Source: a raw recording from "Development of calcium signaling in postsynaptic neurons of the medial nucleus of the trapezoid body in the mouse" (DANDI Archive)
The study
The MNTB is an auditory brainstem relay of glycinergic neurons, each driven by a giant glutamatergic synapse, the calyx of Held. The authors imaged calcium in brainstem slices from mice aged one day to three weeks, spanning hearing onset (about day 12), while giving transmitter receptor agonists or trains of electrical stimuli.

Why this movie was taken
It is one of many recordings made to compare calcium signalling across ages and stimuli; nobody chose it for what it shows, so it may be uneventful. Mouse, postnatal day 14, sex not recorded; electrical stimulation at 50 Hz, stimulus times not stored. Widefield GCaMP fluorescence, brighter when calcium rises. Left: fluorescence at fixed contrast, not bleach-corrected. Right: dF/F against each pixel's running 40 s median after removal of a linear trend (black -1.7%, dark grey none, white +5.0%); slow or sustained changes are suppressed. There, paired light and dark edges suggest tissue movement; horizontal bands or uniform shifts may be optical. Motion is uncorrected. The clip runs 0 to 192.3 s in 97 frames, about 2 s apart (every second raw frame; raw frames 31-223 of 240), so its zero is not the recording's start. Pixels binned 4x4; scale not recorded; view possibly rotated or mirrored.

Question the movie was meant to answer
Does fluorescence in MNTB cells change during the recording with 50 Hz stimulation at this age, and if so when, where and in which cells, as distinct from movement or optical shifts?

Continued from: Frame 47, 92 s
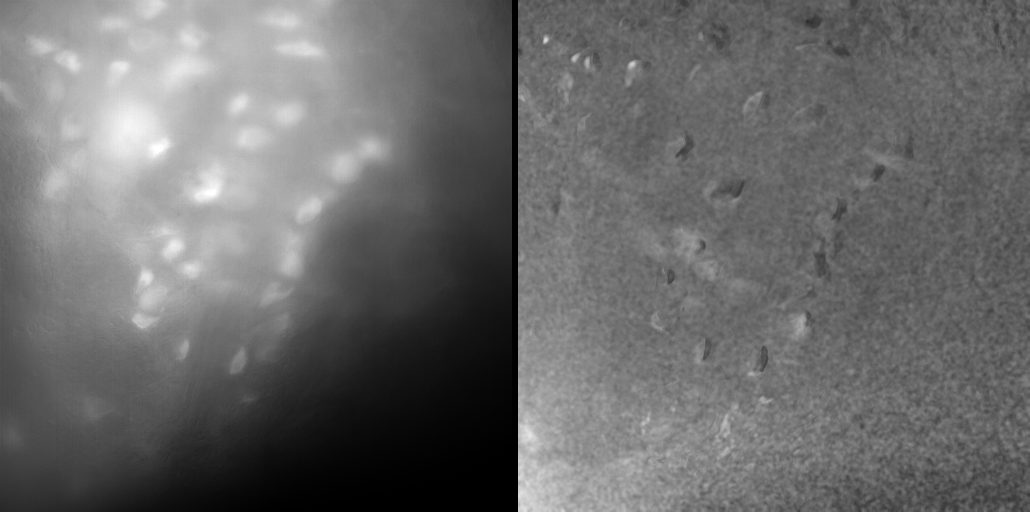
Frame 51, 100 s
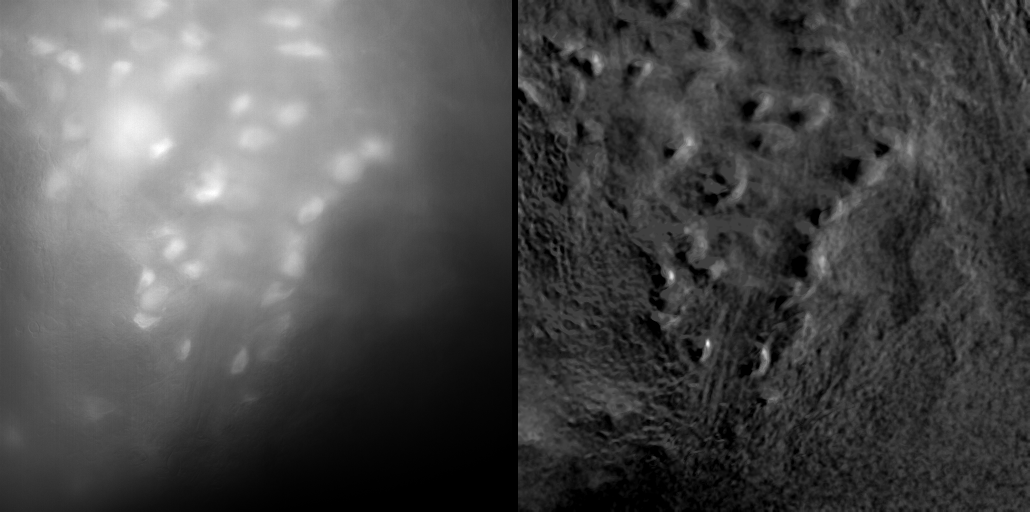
The calcium rise in the MNTB peaks at 94 s and is already subsiding when the slice moves. At the peak the two clustered somata stand 2 to 3% above their level before 90 s, about 1% more than adjoining tissue, and the dim border soma behaves similarly; the small sparse-end soma and a few faint bodies join weakly. The diffuse signal also peaks, strongest in the cell-poor corner away from the dim tissue. By 96 s it has nearly gone, whereas the clustered somata stay about 1% above their surroundings, so those cells clear calcium more slowly than the neuropil. Onset, peak and decay within a few seconds fit a brief train, which opens voltage-gated channels and glutamate receptors until pumps and exchangers catch up. Most other somata show no rise of their own.

At 98 s the slice jumps toward the dim tissue, reaching nearly a tenth of a soma's width by 100 s, and somata, fibres and cell-poor tissue take on relief together. This ends reliable reading of the decay. The tissue-wide fall by 100 s is therefore optical or focal rather than clearance. The slice also moves within seconds of the rise in this animal's 100 Hz recording, so stimulation may disturb the tissue, but perfusion is equally possible.

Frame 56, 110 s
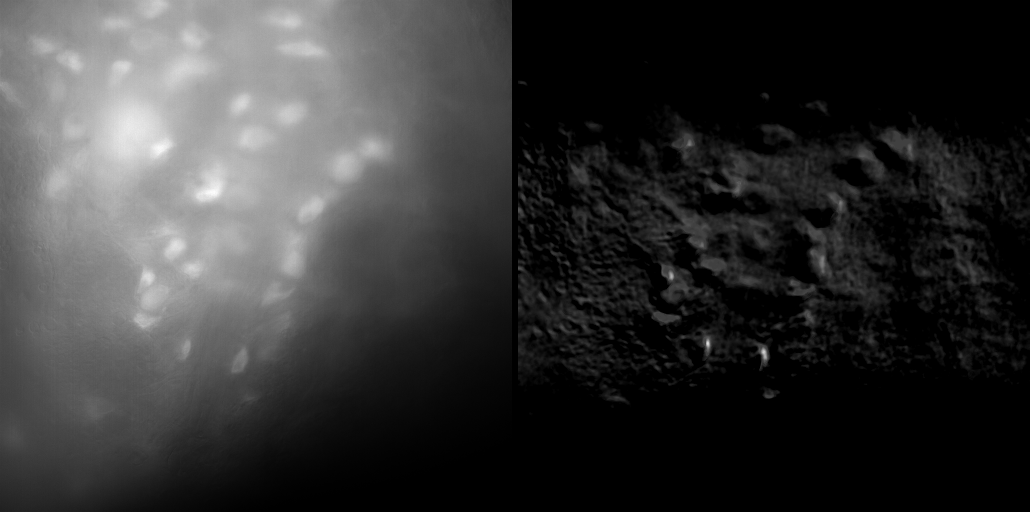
No new calcium rise is recognisable in the MNTB principal neurons, and the slice holds its displaced position. It reaches its farthest point toward the dim tissue at 102 s, about a tenth of a soma's width from where it sat at 96 s, and stays close to it through 108 s. The relief on somata still turns between 102 and 104 s, with obliquely placed light edges replacing side-facing ones along the labelled border and above the brightest central soma. With so little sideways movement then, a focus change or a shifting baseline is likelier than a second step.

Over the same step fluorescence falls by a further 1% in somata, fibres and cell-poor tissue, to almost 3% below its level before 90 s, and then levels off. A loss shared by tissue with and without cells argues against calcium clearance. Somata that now stand out are mostly only near baseline, so they give no evidence of calcium entry.

At 110 s the outer bands collapse within one 2 s step, as at 30, 74 and 90 s, again optically. The end of the 92 to 96 s rise cannot be followed through this disturbance.

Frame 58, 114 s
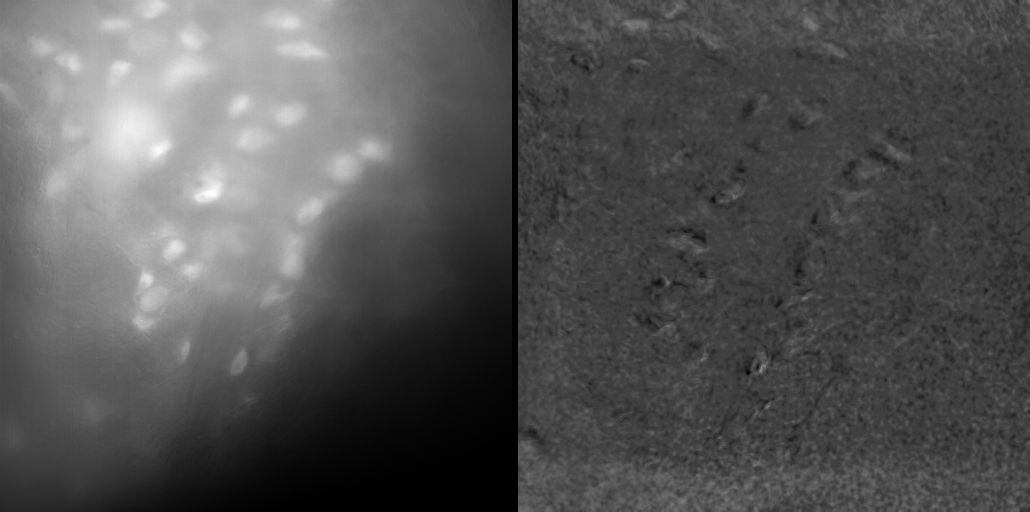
The MNTB principal neurons show no new calcium rise, and the slice swings away from its displaced position. At 112 s the dark bands have lifted, and somata and fibres keep strong relief. By 114 s most of that relief is gone: the slice has come back more than halfway from the dim tissue and, between 112 and 114 s, has also moved toward the sparse end by about a twentieth of a soma's width. Tissue relaxing after a mechanical disturbance could do this, though it is not a simple return to its earlier place.

Somata, fibres and cell-poor tissue regain less than 1% of their fluorescence and remain about 2% below the level before the move. The dF/F reaches baseline mainly because the baseline now includes the displaced period. The preceding deficit was therefore displacement, defocus or illumination rather than calcium clearance.

With most somata readable again, the remaining marks in the dense cluster and along the border are small paired edges. The two neurons that rose at 92 s show no filled brightening, so their calcium is probably back near rest. The modest brightness of the outermost bands includes cell-poor tissue and is probably optical.

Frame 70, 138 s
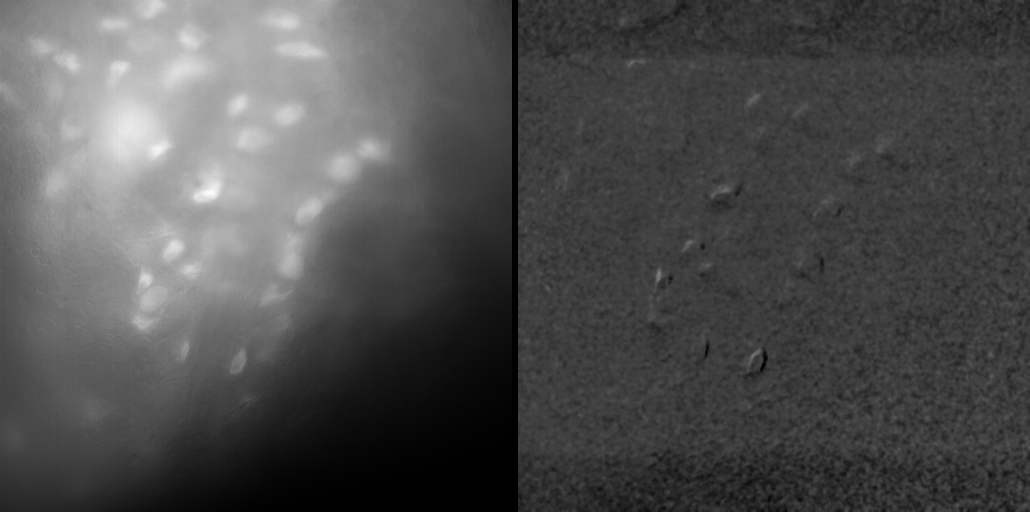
The MNTB principal neurons show no new calcium rise, and from 130 s a quieter slice makes that absence more informative. The slice completes its move toward the sparse end by 116 s, so at 118 s somata and fibres carry light lower margins and darker opposite flanks. It then drifts slowly back, by about a thirtieth of a soma's width to 134 s, and the relief fades. Fluorescence meanwhile declines by about 1.5% in labelled tissue and 1% in the dim tissue, so much of the fading dF/F is a gradual tissue-wide loss, from optics, focus or bleaching, rather than calcium clearance from neurons.

At 134 s nearly all somata are flat, arguing against a large, brief rise then, though a sustained one would be suppressed.

By 138 s the two small sparse-end somata and several clustered and border cells gain dark edges toward the dim tissue and light edges opposite, suggesting continued slight drift away from it. The darker outer bands are again probably optical.

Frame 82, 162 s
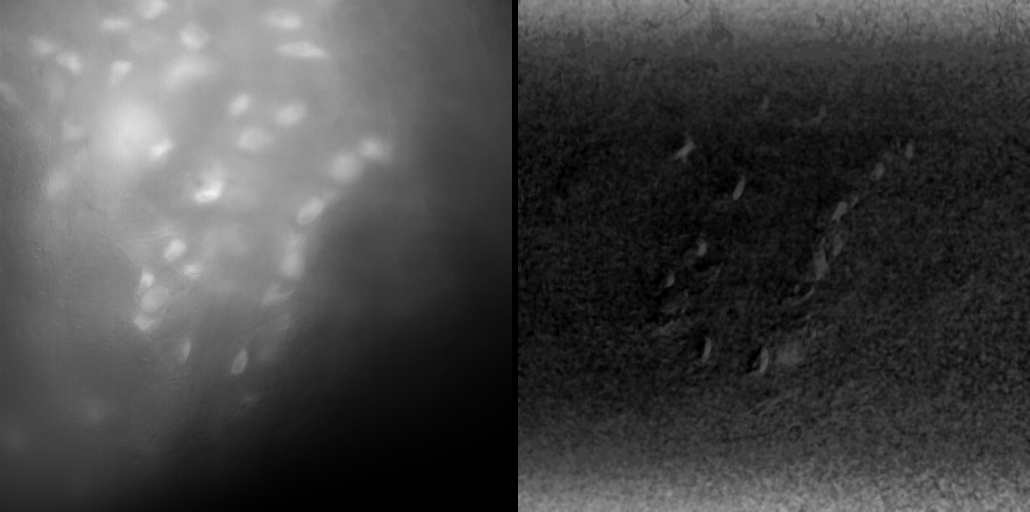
A spontaneous calcium event probably recurs beside the sparse end, while the MNTB principal neurons as a population show no new rise. From 160 s a compact spot just beyond the larger sparse-end soma, toward the dim tissue, gains about 0.7% on its surroundings and holds through 162 s. It lies where a similar spot rose near 36 s and stays filled when slice movement is allowed for, so the same deeper neuron, process or glial cell is probably active again. It did not stand out at 92 to 96 s, so it need not belong to the neurons a train recruited.

The slice drifts one way and then reverses. Until 146 s the dark edges facing the dim tissue strengthen on clustered, border and sparse-end somata, supporting the drift away from it. At 150 s the slice steps away from the sparse end, turning the edges obliquely. By 154 s it is moving toward the dim tissue, and by 158 to 162 s light crescents face that way on many somata. Calcium entry would not reverse sides across the whole population.

Fluorescence falls by almost 3% from 150 to 162 s in labelled tissue and falls in cell-poor tissue too, so an optical or focus change is likelier than clearance and could mask a small response.

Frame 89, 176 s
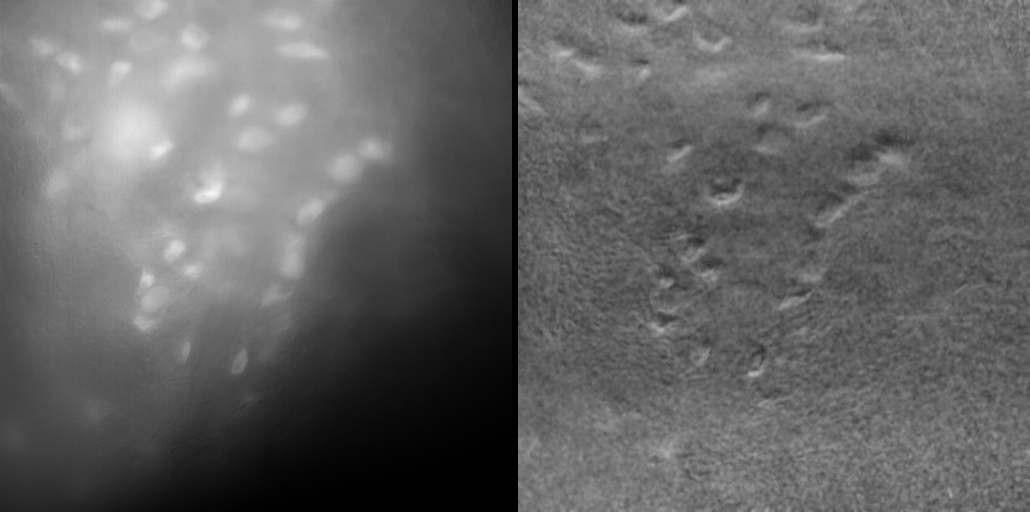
The spot beside the larger sparse-end soma appears to clear its calcium, while the MNTB principal neurons as a population show no new rise. The spot is still about 0.7% above its surroundings at 166 s, then falls over 168 to 170 s and is gone by 172 s, while the slice moves very little. A filled spot fading in place fits calcium leaving a deeper cell or process better than displacement, and it outlasts the crescent on the neighbouring soma.

The crescents facing the dim tissue fade from 162 to 168 s although the slice keeps its new position, so the baseline is catching up. By 172 s somata in the middle strip are almost flat, so no large, brief rise is visible there, although a sustained one would be suppressed. At 176 s somata from the upper group to the sparse end take on dark upper and light lower edges within one 2 s step. Calcium entry would not impose one polarity on so many cells; the slice has stepped slightly toward the sparse end.

The outer bands' collapses at 168 and 174 s cross cell-poor tissue, are probably optical, and hide the upper somata.

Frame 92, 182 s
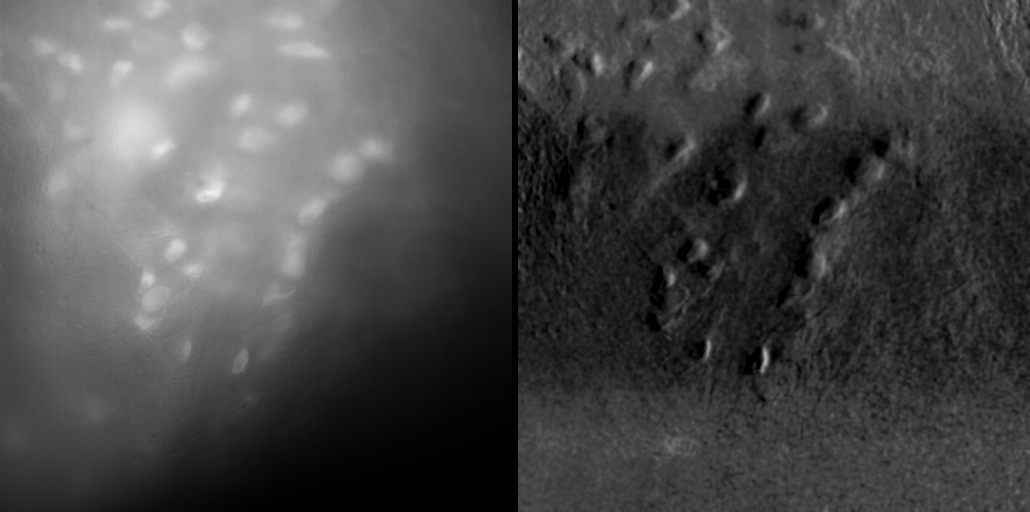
The MNTB principal neurons show no new postsynaptic calcium rise, and the slice makes its largest single jump toward the dim tissue. The 176 s shift was brief: by 178 s its relief has nearly gone and the slice is back where it was at 174 s, leaving only faint light patches on a few clustered and sparse-end somata, too weak to call calcium entry. At 180 s almost every readable soma, along with the fibres, gains a dark flank and a light flank facing the dim tissue beyond the labelled border. The slice has stepped that way by about a twentieth of a soma's width, as at 98 s, and has only begun to return at 182 s. No filled somata precede this jump, unlike the one at 98 s.

The dF/F drop in the middle strip at 180 to 182 s includes cell-poor tissue, so optical change or defocus is likelier than calcium clearance, and it could hide a modest response.

One small light patch in cell-poor tissue well past the sparse end shows at 176 to 182 s, but with movement allowed for it barely departs from its surroundings, so surface texture explains it better than a calcium-loaded process.

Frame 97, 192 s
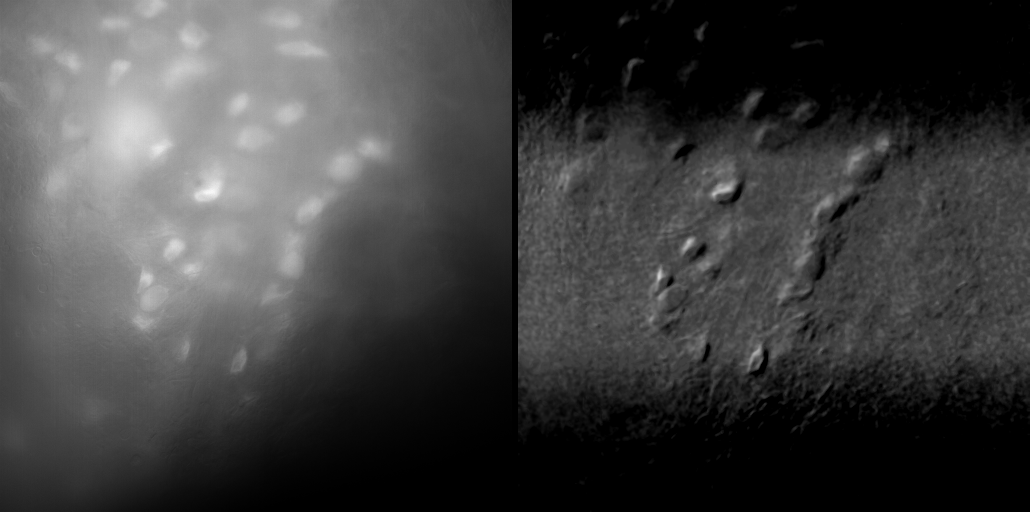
The MNTB principal neurons end the clip with no new calcium rise, and the slice drifts steadily back from its 180 s displacement. It retreats from the dim tissue in every step from 184 to 190 s, and also from the sparse end after 184 s. The relief on somata is almost gone at 186 s because the slice is then passing through its baseline position, and nearly all cells match their surroundings, arguing against a large, brief calcium rise then. By 190 s the slice has passed beyond that position, so the relief returns with reversed polarity, light flanks away from the dim tissue and dark flanks toward it. The clustered and border somata gain nothing clear on their surroundings.

The outer bands brighten by 190 s and collapse at 192 s across cell-poor tissue too, probably optically, hiding the upper somata. The small patch past the sparse end is indistinct by 186 s and gives no support for a calcium-loaded process.

Across the clip, the only rise with the timing and filled cells expected of a train is the one at 92 to 96 s; small or sustained responses elsewhere could be missed.

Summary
MNTB principal neurons relay auditory timing. Each calyx of Held releases glutamate onto a soma, which depolarises and admits calcium through NMDA receptors and voltage-gated channels until pumps, exchangers and buffers restore rest. Work elsewhere shows that AMPA currents speed up and NMDA currents shrink as this synapse matures [PMC9200272], so each spike at P14 may admit little calcium.

Here a few dozen GCaMP-labelled bodies, probably mostly principal neurons, stayed near rest for most of the clip. The exception began between 90 and 92 s and peaked at 94 s. Two neighbouring clustered somata and a dim border soma filled to about 2 to 3% above their earlier level, a few others joined weakly, and the tissue rose diffusely by roughly 0.5 to 1.5%, most on the cell-poor side away from the dim tissue. The diffuse part had nearly gone by 96 s, before the slice jumped at 98 s. Separate, probably spontaneous events occurred in a deep central patch (peak near 6 s) and in a spot beside the larger sparse-end soma (about 36 to 54 s and again 160 to 170 s).

The slice repeatedly shifted, by up to about a tenth of a soma's width, notably at 40 to 54, 98 to 116, 150 to 160 and 176 to 192 s, giving somata paired light and dark flanks. Outer bands dimmed by about 5% at times such as 30, 74, 90, 110, 168 and 192 s, in proportion to brightness and regardless of cells, so they are illumination or exposure changes. Fluorescence among the cells was about 6% lower at the end than at 88 s, mostly lost around the movements at 98 to 104 and 150 to 160 s.

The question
Mostly answered. Fluorescence changed with a likely train response at 92 to 96 s, in a few somata plus surrounding tissue. The cells filled to their outlines while the slice was nearly still from 90 to 92 s, and three 100 Hz recordings of this study with the same frame window, one from this animal, begin to rise in the same 2 s step. The stimulus time is not stored, so the link remains an inference, and part of the diffuse rise could be optical. Most other soma signals are movement, such as the edges at 44, 98, 180 and 192 s, or a baseline taken while the slice sat elsewhere. The band changes are optical. Most somata showed no rise of their own: their calyces may not have been recruited, or calcium entry was too small, too sustained or fell between sampled frames.

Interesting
1. Only a few somata stood out from the diffuse rise at 92 to 96 s. Stimulated axons may have reached few calyces, or most P14 cells may have admitted too little calcium. The filled cells are clear; the reason is a guess. Repeats at several stimulus strengths with recorded stimulus times, and glutamate receptor blockers or tetrodotoxin, would test this.

2. A spot beside the larger sparse-end soma rose by about 1% and then 0.7%, each time lasting 10 to 20 s, but did not stand out at 92 to 96 s. Its slowness suggests a glial cell, though a deep neuron or dendrite is possible. The recurrence is fairly clear; identity is not. A glial marker and tetrodotoxin would separate these.

3. In the likely response the diffuse signal decayed sooner than the clustered somata, which stayed about 1% above their surroundings at 96 s. Thin processes with a high surface-to-volume ratio may clear calcium faster, but an optical share of the diffuse signal could mimic this. Confidence is low, since movement cut the decay short. Motion-corrected full-rate imaging with soma-targeted GCaMP would test it.

